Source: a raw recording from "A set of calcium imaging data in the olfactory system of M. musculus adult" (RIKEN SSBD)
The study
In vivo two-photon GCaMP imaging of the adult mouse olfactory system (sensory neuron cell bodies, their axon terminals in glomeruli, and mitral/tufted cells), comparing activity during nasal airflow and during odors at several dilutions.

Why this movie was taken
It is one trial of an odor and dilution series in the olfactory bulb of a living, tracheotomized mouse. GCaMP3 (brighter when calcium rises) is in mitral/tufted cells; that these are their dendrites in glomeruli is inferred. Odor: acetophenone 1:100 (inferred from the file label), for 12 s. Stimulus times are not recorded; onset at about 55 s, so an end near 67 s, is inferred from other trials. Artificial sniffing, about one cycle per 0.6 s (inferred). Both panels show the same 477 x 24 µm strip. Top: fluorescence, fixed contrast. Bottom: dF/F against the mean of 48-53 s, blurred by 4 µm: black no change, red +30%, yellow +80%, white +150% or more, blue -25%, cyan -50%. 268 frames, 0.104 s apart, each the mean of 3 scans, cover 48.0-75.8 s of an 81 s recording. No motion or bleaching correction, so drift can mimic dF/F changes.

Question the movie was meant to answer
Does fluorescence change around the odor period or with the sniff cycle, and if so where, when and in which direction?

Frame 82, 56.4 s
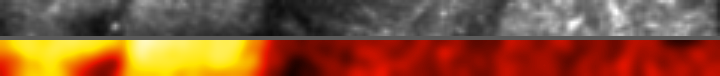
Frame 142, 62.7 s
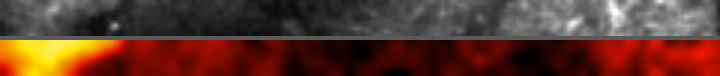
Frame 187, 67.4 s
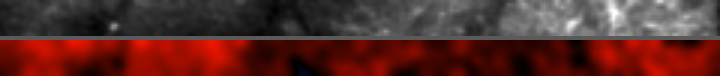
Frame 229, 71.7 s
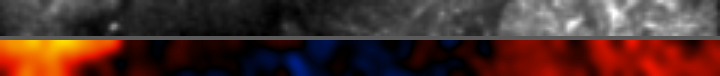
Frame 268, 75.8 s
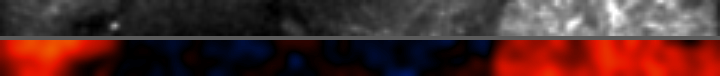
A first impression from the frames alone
The strongest odor responder drops out for about one sniff near inferred offset, then resumes for at least 8 s. Seen: the far end still pulses at 66.8 s, then fades to near baseline by 67.8-67.9 s with no pulse. It returns within about a frame near 68 s. The pulse near 69.3 s is at least as strong as those just after the gap, and pulses then decline slowly. The bright tufts peak during the gap, so sniffing has not stopped. The earlier notes report the same gap 12.5 s after onset in three other trials. Simple washout predicts a smooth decline, not a silent cycle and a full restart. Inference: the odor line may switch and briefly deliver clean air before residual odor returns. Alternatively, an offset-locked inhibitory volley or a block of sensory transduction may silence one inhalation. The missing pulse and restart are clear; the cause is not.

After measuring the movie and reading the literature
One silent sniff after odor, then response resumes
In 4 of 4 recordings of one imaged region, a group of mouse smell-circuit fibres pulsed with 20 sniffs of odor, missed the 21st and then resumed for about eight seconds; a brief lapse in odor delivery is the likeliest cause but was not tested.

The cause could not be tested: there is no odor trace, blank trial, other odor duration or sensory-axon movie. What follows separates what is seen from what is inferred.

Seen. The far end holds the mitral/tufted group with the most sustained acetophenone response, one calcium pulse per artificial sniff. In 4 of 4 trials of apparently one field, it gives 20 pulses, skips one, and resumes to the end of the file. Of 130 cycles examined, only these 4 lack a pulse. Later peaks reach 81-94% of the last odor pulses, so the restart is large but incomplete. Onset varies by 0.7 s, and the gap follows it at 11.86-11.96 s, making it the first inhalation after the inferred end of the 12 s odor. Repeats in one field do not establish generality across animals, odors or durations.

The sniff was not missed: two bright subgroups keep their airflow pulses in all four trials, with one value about 2 SD low but at pre-odor size. The far fall is no faster than an ordinary fall and does not undershoot. One bright subgroup drops to about its pre-odor trough and climbs again; the other barely changes, and so does not support the same reading.

Also seen, and unlisted: the dim neighbour and central groups rise in the silent cycle above all nine late-odor cycles in 4 of 4 trials, barely so for the central group in FOV2_15; they then sink to baseline. OFF responses and rebound are established in the bulb.

Could processing have made it? Each frame averages three scans and the display is blurred, which smears pulses but cannot delete one cycle in one group while adding to its neighbour. Shifts are 0.25 px or less, frames are not duplicated, and clipping is negligible. The file is an excerpt ending at 75.8 s, so the end of the second response is unseen.

Inferred, about 60%: odor-free air arrives for one inhalation at switching, then residual odor at a lower, declining level. Against it, neighbours rise, and simple desorption would make sniff 21 richer than sniff 22, so a special flow transient is needed. Bulb inhibition or a sensory-neuron block remains possible.

The nearest paper opened attributes small post-odor transients to incomplete clearance; another equalised line impedances to minimise switching transients. What remains is the silent sniff before the restart, not seen in the passages read. The source paper could not be read. The observation is solid; its likely cause is technical, and it warns against reading late responses as neural afterimages.

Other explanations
1. Offset-locked inhibition within the bulb silences the far group for one sniff (about 18%). For: offset locking; opposite sign in neighbours in 4 of 4. Against: no faster decay or undershoot, though a passive-looking fall also follows if inhibition merely blocks the next pulse; brB loses its odor component too. Untested: sensory-axon input.
2. Sensory-neuron silence or block at offset, then recovery (about 12%). For: high dose; ramping restart (1.34, 1.75, 1.92). Against: pulses steady up to sniff 20.
3. Brief concentration surge that blocks the far group and recruits neighbours (about 5%). For: neighbours rise. Against: odor onset caused no silent cycle; brB falls.
4. Missed or altered sniff (about 3%). Against: airflow pulses of both bright subgroups persist in 4 of 4.
5. Motion, focus, clipping or splicing (about 2%). Against: shift 0.25 px or less in 4 of 4, no duplicated frames, black pixels in far ROI 0.3% or less, opposite signs in adjacent groups.

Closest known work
Nearest opened: PMC6597857 (passages): artificial inhalation with two-photon imaging of mouse M/T cells; small transients just after odor are attributed to incomplete clearance in front of or inside the nose. Same: post-odor pulses. Left as new: a silent sniff before the pulses resume, not seen in the passages read.
PMC13066794 (opened): mouse M/T glomerular OFF responses, anticorrelated with ON, long-lasting, PID-checked delivery. Same: some glomeruli rise and others fall after offset. Differs: no one-sniff gap with restart in passages read.
PMC6397952 (opened): M/T cells signalling concentration decrements on a single sniff; line impedances equalised against pressure transients, PID used. Differs: concentration step imposed and measured.
PMC3578271 (opened): OFF juxtaglomerular cells, verified with three durations. Differs: other cell type, no gap in the responder.
PMC4585128 (queried, no matching passages): habituation after 30 s odor; abstract only.
Patterson et al. 2013 odor afterimage: recalled, not retrieved.

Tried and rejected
Missed sniff, motion, duplicates, clipping: rejected. Fixed recording time: rejected, onset and gap shift together by about 0.7 s. Faster-than-ordinary fall as a sign of active inhibition: not seen. Earlier wording that the whole bright group returned to its pre-odor trough was too wide: it holds for brB, not informatively for brA. A period fit with residual SD 0.17 s was discarded as cycle counts were rounded to a wrong period; direct counting replaced it. Phase lag of the dim neighbour after the gap was not used because its modulation is small. Unlisted file refused.

